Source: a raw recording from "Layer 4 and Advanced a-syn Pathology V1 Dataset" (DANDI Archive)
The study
Alpha-synuclein preformed fibrils, which seed Lewy-like aggregates, were injected into mouse primary visual cortex (V1). Neuronal calcium was then imaged in vivo, in layer 4 (Scnn1a-Cre:GCaMP8s mice, 3-6 months after injection) and at an advanced stage (Thy1-jRGECO1a mice, 11-13 months).

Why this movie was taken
It is one of many recordings made to follow activity in V1; nobody chose it for what it shows. It is a spontaneous-activity run in live Thy1-jRGECO1a mouse 1226, 12 months after injection; the file does not say whether fibrils or control. Two-photon imaging at 10 Hz shows jRGECO1a, a red calcium indicator in excitatory neurons that brightens when they fire; it does not label aggregates. Left: fluorescence, fixed contrast. Right: same field, dF/F above each pixel's 30th percentile in this clip, black 0% to white +49%; fine speckle is noise, embossed edges are tissue motion. The clip is 59.6 s, 150 frames about 0.4 s apart, from raw frames 1623-2222 of 3000, four averaged per frame. Frames were rigidly aligned (shifts up to 8 px) and smoothed in space and time, so brief events are blurred. Scale not recorded; the view may be rotated or mirrored.

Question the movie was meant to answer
Which parts of this V1 field, if any, change in calcium signal during spontaneous activity, when, and are any changes local or shared?

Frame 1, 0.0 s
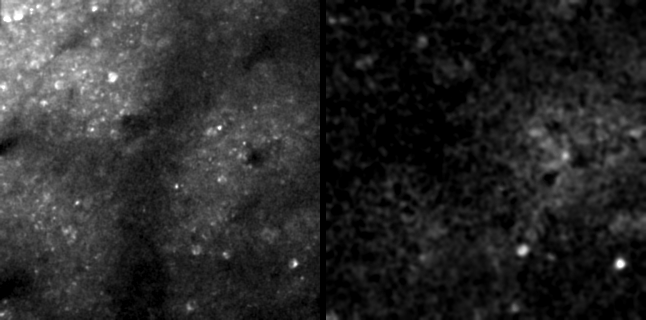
The system is a patch of visual cortex in a live mouse, where excitatory neurons carry jRGECO1a. When such a neuron spikes, voltage-gated channels admit calcium, the indicator brightens within tens of milliseconds, and it dims again as pumps and buffers clear the calcium, with a half-decay of about 0.11-0.18 s in other Thy1-jRGECO1a V1 recordings (PMC6181368), so signals lasting a second or more imply continued firing. Some cell bodies stand out as small discs or rings, set in a hazy neuropil of intermingled dendrites and axons. The broad dark bands and small dark pits are probably vessels, or their shadows, because blood absorbs light and carries no indicator. The many steady bright puncta need not be active: jRGECO1a accumulates in lysosomes in a form that does not respond (PMC4846379), and ageing neurons gather autofluorescent lipofuscin.

Without an imposed stimulus, the run tests whether spontaneous firing is confined to single cells or shared through recurrent circuits and brain state. Aggregates are unseen and the treatment is unknown, so pathology cannot be judged here.

At this moment the network is mostly quiet, with sparse activity. Two well-separated compact sources on the pit's side of the band, each matching a cell body, stand about 40 and 55% above baseline, so these neurons have probably fired recently. Neuropil around the vessel-like pit is raised by about 10%, perhaps from local synaptic input, although the dark-edged patches there suggest some motion.

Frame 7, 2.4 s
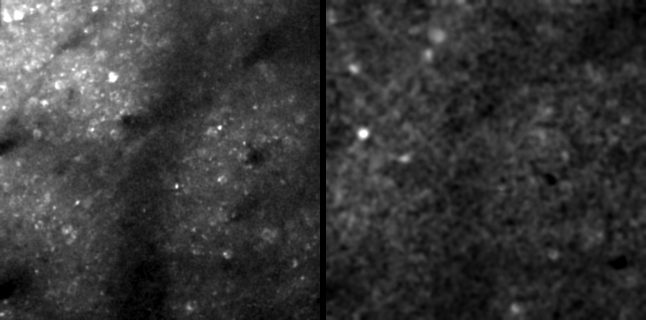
The network passes from sparse firing through a lull into a shared rise in calcium. The two neurons active at the start recover first: one loses more than half its signal within 0.4 s, as expected when firing stops, while the other fades over roughly a second, slower than the indicator needs, so it probably kept firing at a falling rate. The neuropil raised around the vessel-like pit fades too, and from 0.8 to 1.6 s most of the field sits near baseline.

From 2.0 s the neuropil brightens on both sides of the dark band, reaching about 10% in every region by 2.4 s. One previously quiet neuron rises steeply, and several other compact sources in the same region rise more modestly. Synchronous recurrent input, or a change in arousal, probably drives many fine processes while only a few somata fire strongly.

The neuron that decayed later now lies about 10% below its reference level, within the raised haze. The steady puncta around it and across the field keep their contrast, so it has probably fallen silent rather than left the focal plane. The shared rise therefore bypasses this recently active cell.

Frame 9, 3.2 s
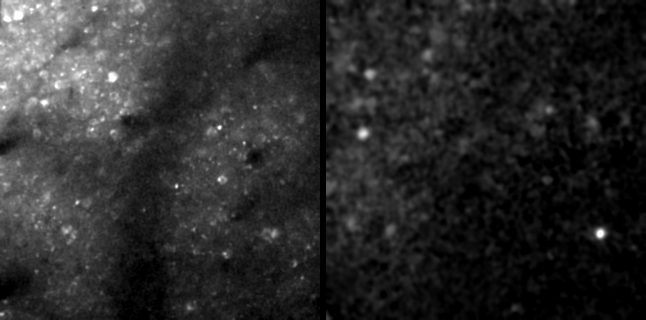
The shared rise proves brief. Neuropil calcium still hovers at its raised level at 2.8 s, then falls at 3.2 s, most completely on the far side of the dark band from the neuron that led the earlier rise. Near that neuron some haze persists, so the shared drive probably ended or calcium cleared unevenly.

Against this decline, a soma across the band climbs steeply from 2.8 to 3.2 s, while its touching neighbour changes little. Such a compact rise against a falling background points to this cell's own spiking, perhaps a late burst, rather than neuropil contamination. The earlier leader dims only by 3.2 s, while another soma near it brightens, so somata peak at different times.

The two somata that stood dark in the haze at 2.4 s now part ways. The low-corner one stays more than 10% below its reference level, while the ring-like soma nearer the band begins a slight rise. Steady puncta keep their contrast, so the two cells probably differ in firing, one still silent and the other starting to spike.

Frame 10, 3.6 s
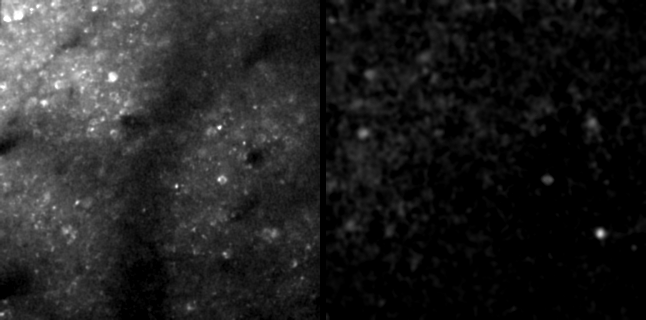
The shared episode winds down as calcium clears from both processes and cell bodies. Neuropil falls again, now also in the region of the earlier leader, where haze had lingered, although a trace remains there while the far side of the dark band sits close to baseline. This supports uneven clearance or a slightly longer-lasting drive on that side, rather than a separate sustained state.

The two brightest somata in the leader's region both lose much of their signal within 0.4 s. The late-firing soma across the band has also begun to dim but stays the brightest in the field, as expected if its burst ended more recently.

One ring-like soma nearby goes against the trend, continuing a modest rise to about 15%. It probably fired a few spikes, since puncta around it have not brightened as they would with sharper focus. Activity is thus returning to scattered single cells.

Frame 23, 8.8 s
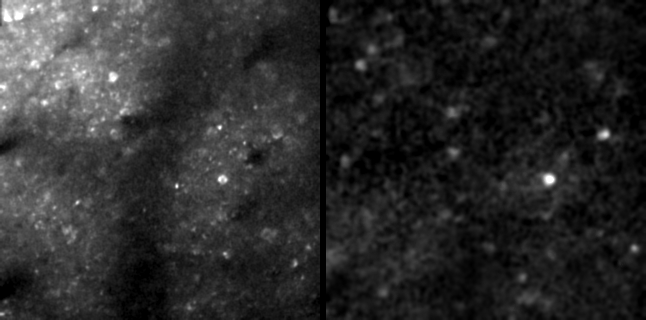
The network cycles through shared activity, near-silence and renewed firing. The wind-down at 3.6 s was only a pause: by 4.4 s neuropil calcium has risen again, mostly on the far side of the dark band, and the ring-like soma there completes its slow climb to a first clear transient. A weaker haze spreads across the field at 5.2 s. The late-firing soma dims until 4.0 s, then climbs to a second peak at 5.2 s, suggesting another burst, and a low-corner soma fires at 5.6 s. By 6.4 s nearly the whole field is at baseline, probably because shared drive lapsed and calcium cleared.

Recovery is staggered. From 7.2 to 8.0 s the low corner's neuropil is raised alone, with a soma inside it and another beyond the vessel-like pit both rising above 30%; puncta keep their contrast, so local input fits better than focal drift. By 8.8 s weak haze has spread widely and several somata are active. The ring-like soma, at or below baseline from 6.4 to 8.0 s, now rises most steeply, and a cell beside the pit joins it. Such compact jumps favour strong spiking.

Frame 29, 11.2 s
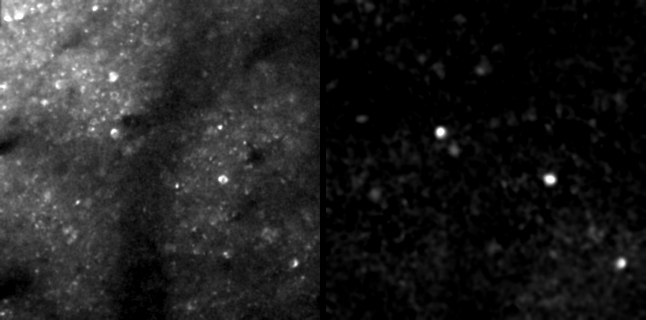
Shared drive lapses and activity hands over between individual neurons. Neuropil haze peaks near 9.2 s, has largely faded by 10.0 s and sits near baseline over most of the field by 11.2 s, yet several somata stay or become bright, so their spiking is not simply tracking the widespread signal.

Three neighbouring neurons beside the dark band peak in turn: the first at 9.2 s, the next around 10.0 s, and the third climbs from 10.4 s to become strongly active as the second clears. This could be a local sequence, but one pass cannot show that they drive each other. Another soma across the band, in the low corner, rises by 9.6 s and holds its calcium for over a second, probably through repeated spiking.

The ring-like soma loses two-thirds of its signal between 9.2 and 9.6 s, reaches baseline by 10.0 s and is strongly bright again from 10.8 s, suggesting two bursts. That fall is not too fast for jRGECO1a, whose half-decay in Thy1 neurons is under 0.2 s (PMC6181368), and the puncta around the cell do not dim, so ending its burst is explanation enough.

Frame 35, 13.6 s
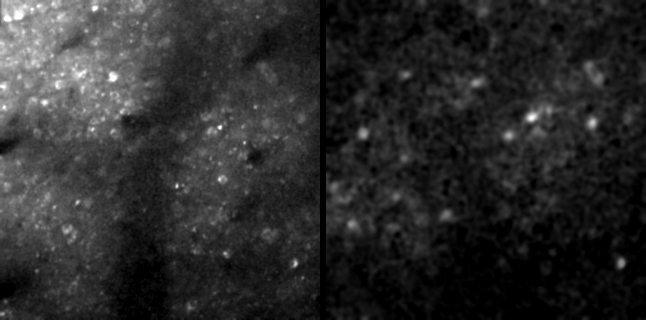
Activity changes hands from two strongly active neurons to a different, larger group, this time with shared drive returning. Both leading somata, one beside the dark band and one near the vessel-like pit, stay very bright until 12.0 s. The band-side cell then loses about half its signal by 12.4 s, while the other fades over more than a second, probably because continuing sparse spikes prolong its decay.

Two neurons across the band hold weak calcium from 11.6 s. One rises steeply by 12.8 s and the other by 13.2 s, so their firing probably intensified before the broad neuropil rise. Haze grows first on the band's opposite side from 12.4 s, then spreads over much of the field at 13.6 s with several more somata, consistent with recurrent recruitment or common input.

The lowest part of the field stays near baseline, and a pale, elongated outline emerges elsewhere. Steady puncta keep their contrast in every region, so uneven regional drive is a likelier cause of this pattern than tilt or defocus.

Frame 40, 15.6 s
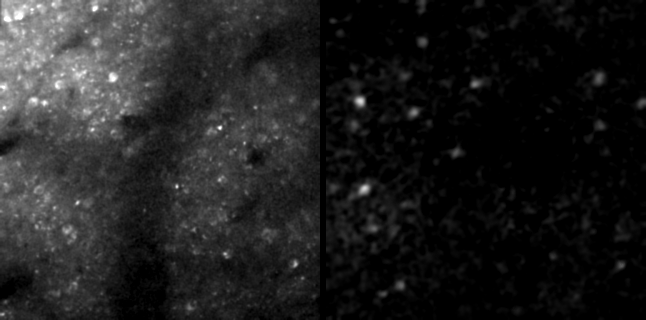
The shared drive now reaches almost the whole field and then lapses, while firing passes to other neurons. Neuropil haze extends weakly into the lowest region by 14.0 s, so that area was probably late or weakly driven rather than excluded. The haze is broad through 14.4 s, then collapses by 15.6 s, more completely around the vessel-like pit than across the band.

Somata peak in a staggered order. One near the pit is already falling at 14.0 s as its neighbour peaks. A compact soma beside the pale outline, another neuron and a lower pair are strongest around 14.4 to 15.2 s. Finally, two cells far across the band brighten, one still rising at 15.6 s as the background falls, which favours its own spiking.

The ring-like soma that fired strongly at 12 s stands dark within the raised haze at 14.4 s and sinks to almost 20% below its reference level by 15.6 s. Its outline stays faintly visible and neighbouring puncta keep their contrast, so it has probably fallen silent. The shared drive thus passes over a cell that burst just before, perhaps through adaptation or inhibition.

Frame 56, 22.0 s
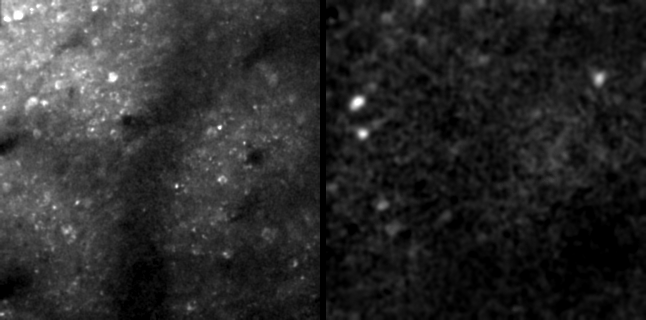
The network falls back to sparse firing, and one neuron then bursts largely apart from the shared drive. The scattered somata of 15.6 s have mostly dimmed by 16.8 s, after a near-silence at 16.0 s, and weak neuropil haze then rises on the vessel-like pit's side of the band and subsides by 17.6 s. A ring-shaped soma between band and pit becomes very bright by 18.4 to 18.8 s, drops to modest signal at 20.0 s, and is strong again at 20.8 s with the surrounding neuropil near baseline. This suggests two bursts of its own spiking. The cell's ring remains visible at 22.0 s after its transient has largely gone, so calcium clearance explains the fall better than defocus.

By 22.0 s shared haze returns, strongest around and above the pit and weakest in the lowest corner on that side, yet this neuron keeps declining. Two somata across the band rise sharply instead, while a cell beyond the pit, rising from 20.8 s, peaks near 21.6 s and is already dimming. Broad input therefore probably recruits only a changing subset.

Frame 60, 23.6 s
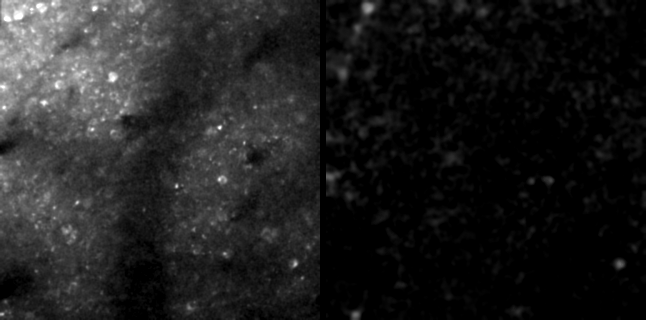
The shared drive peaks and lapses, leaving a few neurons active in an almost silent field. Neuropil calcium spreads more evenly by 22.4 s, weakly reaching the low corner on the pit's side. It then falls first around the pit by 22.8 s and lingers across the band until about 23.2 s, the same uneven recovery as at 15.6 s.

The two strongly active somata across the band peak together at 22.4 s, suggesting common input, but the upper one drops to a trace by 23.2 s while its partner clears more gradually, probably because it keeps firing a little longer. The cell beyond the pit fades earlier. Meanwhile other neurons on the band's far side brighten by 22.8 s, and some hold signal at 23.6 s.

In the quiet low corner, one soma rises from 23.2 s as the background falls. Its own spiking is the likely cause, since steady puncta keep their contrast throughout, and the upper cell's fall is within the speed at which jRGECO1a dims once firing stops.

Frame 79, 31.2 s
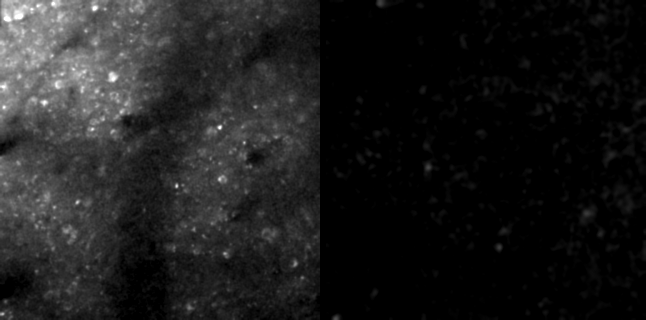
The network is mostly sparse here, with individual bursts standing out against weak, shifting shared input. The low-corner soma on the pit's side peaks near 24.4 s while neuropil is almost silent, then returns near baseline by 26.0 s. That compact, delayed peak supports its own spiking.

Activity passes by 26.0 s to several somata on both sides of the band. The ring-shaped neuron between band and pit is moderately bright, near baseline at 27.2 s with its ring still visible, then modestly bright again at 28.8 s in little haze, so separate bouts of spiking with calcium clearance between them fit better than defocus. The strongest firing is elsewhere: a soma in the lower part of the pit's side climbs from 26.4 s to nearly 50% at 28.0 s, and a cell beyond the pit peaks with it at about 30%, both in near-silent neuropil.

Neuropil is raised mainly across the band and along the upper field at 27.2 s, but more on the pit's side at 30.0 s, probably from changing regional drive. Most of the field is quiet at 31.2 s, with a remnant on the pit's far side.

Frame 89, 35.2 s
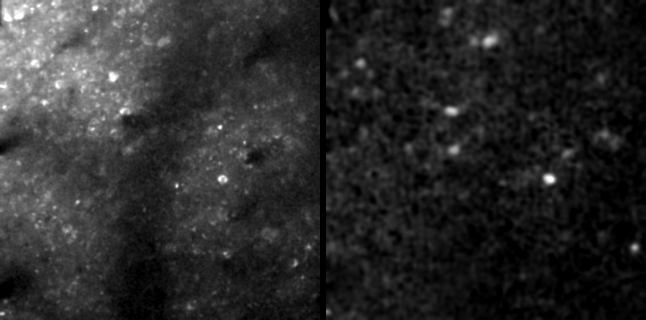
The network goes through a weak, partly local episode and a near-silence, then one neuron fires well ahead of a new shared rise. By 32.0 s a soma across the band from the pit is sharply bright, with a patch of neuropil and small sources near the far edge. The soma loses about half of its signal by 32.4 s while the patch persists, and nearly everything has cleared by 34.0 s.

The ring-shaped neuron between band and pit then rises almost alone, climbing over more than a second to a peak near 34.8 s, and is still very bright at 35.2 s, with its ring visible throughout. This again favours its own burst, probably sustained by repeated spikes.

By 35.2 s neuropil calcium has risen across the field, more strongly across the band, with several somata along the band and one far beyond the pit. Common input or arousal probably recruits them. The ring neuron's lead does not show it triggered the event, since many of its bursts come with little haze. Slight movement may add to the haze.

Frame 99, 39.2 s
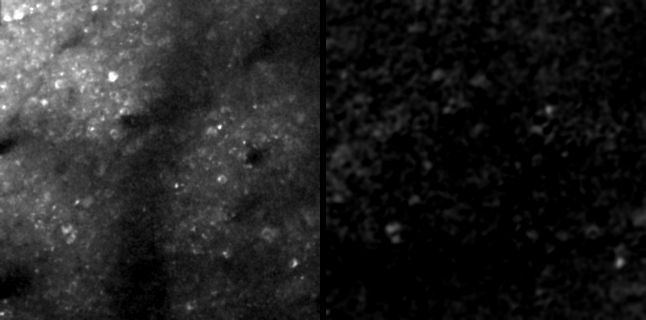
The shared rise lapses, a few neurons fire again, and shared drive then returns with a local bias. Neuropil calcium falls by 36.0 s. The ring-shaped neuron drops to modest signal, becomes very bright again by 36.4 s and clears by 37.6 s, its ring visible throughout, which fits two bursts. Two small sources on its band side outlast the fall in haze, but one is a steadily bright punctum and the tissue shifts slightly here, so movement may explain them as well as separate firing.

By 38.0 s weak haze covers much of the field, strongest in the low corner on the pit's side, around a strongly active soma. That corner was often the weakest before, so it is not consistently poorly driven. The patch clears by 39.2 s while its soma keeps a fading signal, perhaps from longer firing. Beside the patch, a pale soma gains a below-baseline edge, so movement or tilt may inflate the haze, but less easily explains the compact soma. A pair of cells across the band rises as the field quiets.

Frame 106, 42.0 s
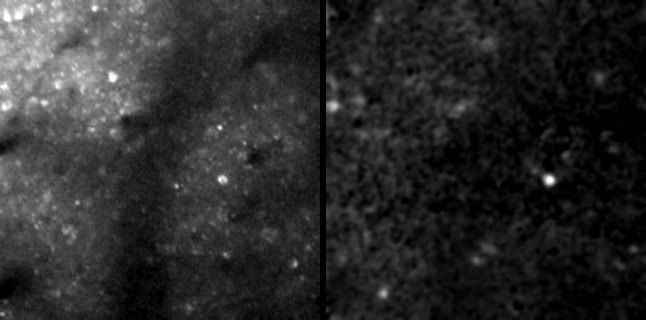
The network falls nearly silent, the ring-shaped neuron between band and pit fires strongly, and a broad rise follows. Residual haze and the paired cells across the band have largely cleared by 40.0 s. The low-corner soma holds calcium longer, strengthens again at 40.4 s and drops by 41.2 s, consistent with renewed spiking.

The ring neuron rises faintly at 40.0 s, peaks at about 80% near 41.2 s and has lost roughly a third of that by 42.0 s, so it probably fires repeatedly for over a second and is already waning. Weaker sources beyond the pit and across the band peak around 41.2 s. Haze is at most faint across the band at 41.6 s and spreads by 42.0 s, staying weakest around the pit as two somata across the band brighten. The ring neuron leads again, as at 35.2 s, but both events recur often enough for coincidence.

Steady puncta across the field lose about 15% of their contrast by 41.6 s, just before the haze. Tissue movement therefore starts first; it may exaggerate the haze, or mark a change in arousal that helps drive it.

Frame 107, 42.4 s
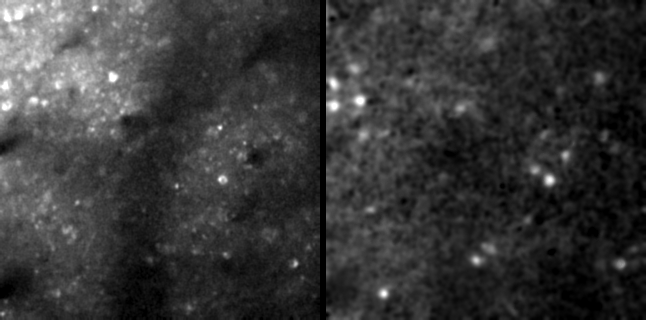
The shared drive now recruits neurons across almost the whole field, most strongly in a small group of cells far across the band. One of that group was already active at 42.0 s. Within 0.4 s two close neighbours climb steeply from weak signals to match it, and two more beside them rise modestly. Such near-synchronous jumps suggest common or mutual excitation, although 0.4 s sampling cannot order their spikes.

Recruitment is not confined there: a lower pair near the band strengthens, the low-corner soma on the pit's side fires again, and two sources near the ring-shaped neuron brighten. Neuropil calcium rises more widely, now reaching the pit's surroundings at about half its strength across the band, so that side was probably late or weakly driven. The ring neuron itself continues to dim with its outline clear, consistent with its burst waning as others join.

Puncta remain blurred by movement, which may add to the haze, but is unlikely to explain so many separate, compact rises.

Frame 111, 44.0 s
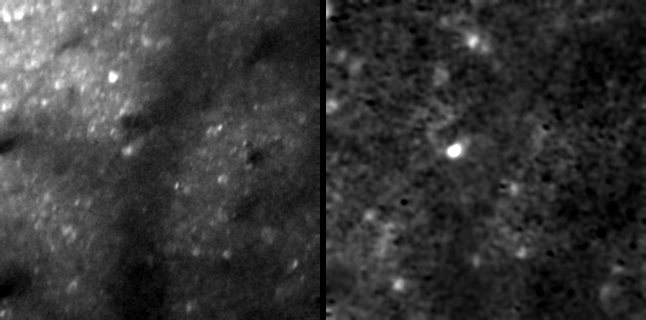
Bright signal passes from the clustered group to a neuron beside the dark band while the shared neuropil rise persists, and tissue movement complicates the handover. Most of the group far across the band holds its calcium through 42.8 s, then falls by 43.2 s. One lower member fades more slowly to 44.0 s, and one at the field's edge keeps much of its signal. Neuropil calcium, however, barely clears: across the field it averages about 11% at 42.8 s and 10% at 44.0 s, easing across the band and edging up in the low corner.

The band-side soma is at most weak at 42.8 s, clear at 43.2 s and nearly doubled in brightness by 44.0 s. Its compact, steep rise fits a burst of repeated spikes. A second soma higher along the band rises by 43.2 s and stays active.

However, steady puncta lose about 40% of their contrast by 43.6 to 44.0 s, the ring-shaped neuron loses its crisp outline as it dims, and pale soma outlines emerge. A focal shift or rapid motion therefore probably deepens some declines and could exaggerate the new cell's brightening, so here the ring neuron's fall cannot be assigned to calcium clearance alone.

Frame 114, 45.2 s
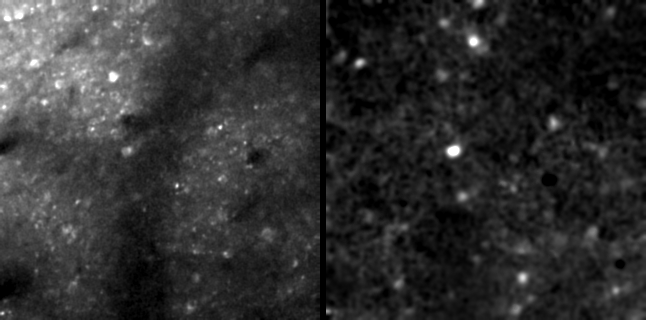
The shared episode continues at a lower level and shifts toward the low corner, while individual neurons fire in a sustained way. Neuropil calcium averages about 7% at 44.8 s, down from 10% at 44.0 s; it thins across the band but grows in the low corner on the pit's side, where it now exceeds 10%. The band-side soma stays strongly active, losing only about a fifth of its signal between 44.4 and 45.2 s. That is far slower than jRGECO1a dims after a burst, so the cell is probably still spiking. Puncta are nearly crisp again by 44.8 s, yet it remains a compact, bright disc, which supports real firing.

Other neurons take turns. Below the pit, one soma fades slightly as another just beyond it becomes strong by 44.8 s. A cell on the pit's upper side and a weaker one at the band edge climb through 45.2 s, while one of the lower pair across the band slowly loses signal.

Two soma-sized spots on the pit's side, the ring-shaped neuron among them, sit below baseline from 44.4 s. They stay low as focus recovers, so these cells are probably quiet within the haze.

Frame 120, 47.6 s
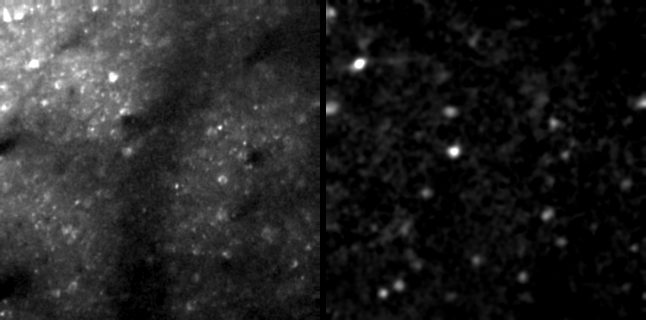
The long shared episode finally ends, leaving scattered single-cell firing. Neuropil calcium holds near 7% through 46.8 s, thickening slightly across the band while it eases in the low corner, then falls to about 1% by 47.6 s. Puncta blur again at 46.4 to 46.8 s, so the small late thickening may be movement rather than a new rise. The band-side soma stays very bright throughout, now more than 4 s, and strengthens again near 47.2 s, so renewed spiking is likelier than slow decay of one burst.

Other neurons fire around it. Far across the band, a soma fades by 46.4 s, then climbs steeply by 47.2 s as the haze falls, suggesting a second burst. A lower soma peaks at 46.8 s while its neighbour holds a weaker signal, and two cells below the pit brighten late.

The ring-shaped neuron climbs from below baseline to about 10% by 47.2 s. Its rise begins while puncta are most blurred, so returning focus cannot explain it and weak spiking probably does. The low-corner soma that was also dark stays below baseline, still quiet. The upper band-side soma fades steadily, probably as its firing wanes.

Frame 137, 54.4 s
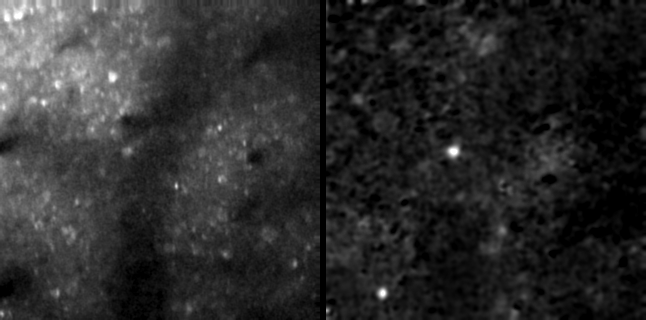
Firing passes from the band-side neuron to cells around the pit, then back, amid weak, shifting shared drive. The band-side soma clears by 48.8 s, ending its long burst, while the ring-shaped neuron and a soma below it become strongly active in an almost silent field. Both still hold calcium at 50.0 s as two low-corner cells join and a weak shared haze peaks near 50.4 s. By 51.2 s only one low-corner cell is strong, so these neurons stop at different times.

Neuropil around the pit rises by 51.2 s and, at 52.0 s, surrounds another ring-neuron transient, while scattered somata on both sides fire. Most of this fades by 52.8 s, but the ring neuron fires once more at 53.2 s with a pair of cells high along the band.

The band-side cell is already weakly raised then, with puncta crisp, and is very bright at 54.4 s, as is one of the lower pair across the band. From 53.6 s puncta blur, losing about a third of their contrast by 54.0 s, so the later haze and the ring neuron's dark spot are unreliable. Both compact rises probably reflect firing, though movement may inflate them; an arousal change might link the two.

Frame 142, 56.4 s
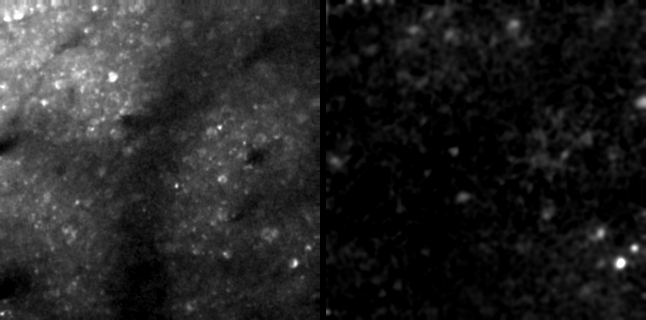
Firing passes from the band-side neuron to a cluster in the low corner on the pit's side as weak shared drive lapses. Neuropil haze is broadest at 54.8 s and largely drains by 56.4 s. The lower-pair cell across the band fades from 55.2 s, and the band-side soma, very bright until then, falls steadily to a trace, consistent with calcium clearance after its burst.

Two low-corner somata rise at 55.2 s. The one nearer the edge is bright by 55.6 s; its neighbour keeps climbing and is the brightest cell at 56.4 s, while a third brightens modestly beside them. Nearby cells firing together suggest local coupling or shared input, but their different time courses argue against one uniform drive.

Puncta sharpen and the ring-shaped neuron returns from below baseline without a transient, which supports defocus earlier. Refocusing may therefore help dim the band-side cell and brighten the third corner cell, but the first two rises began before it was complete, favouring real spiking.

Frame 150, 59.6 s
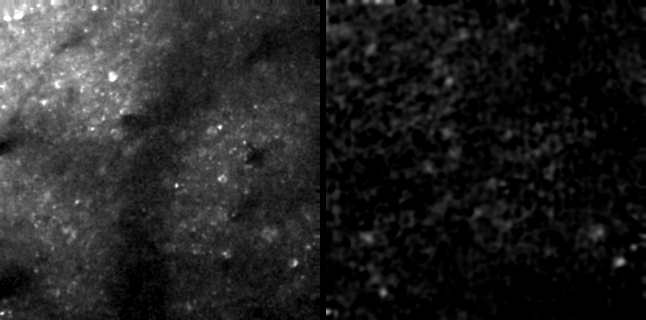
The corner cluster's burst wanes, a brief shared rise follows, and the clip ends with mostly sparse activity. The brightest corner soma holds its calcium until 56.8 s, then falls by more than half by 58.0 s. The third corner cell peaks at 56.8 s and is weak by 57.6 s, while the one nearest the edge fades more slowly, so their firing remains loosely coupled.

Haze spreads at 57.6 and 58.0 s, but puncta have already blurred from 57.2 s and the ring-shaped neuron drops below baseline as its outline softens, recovering without a transient by 59.2 s. Movement therefore may inflate the shared rise and deepen the third cell's fall. Across the band, one lower soma jumps from weak to very bright by 58.0 s, holds while the haze drains at 58.4 s, and then fades to about a third of its peak, which favours its own burst.

At 59.6 s, two of the corner cells rise modestly, perhaps with new spikes; the fine speckle elsewhere looks like noise. Across the clip, local bursts recur within and between shared rises, whose extent is uncertain only where the image blurs.

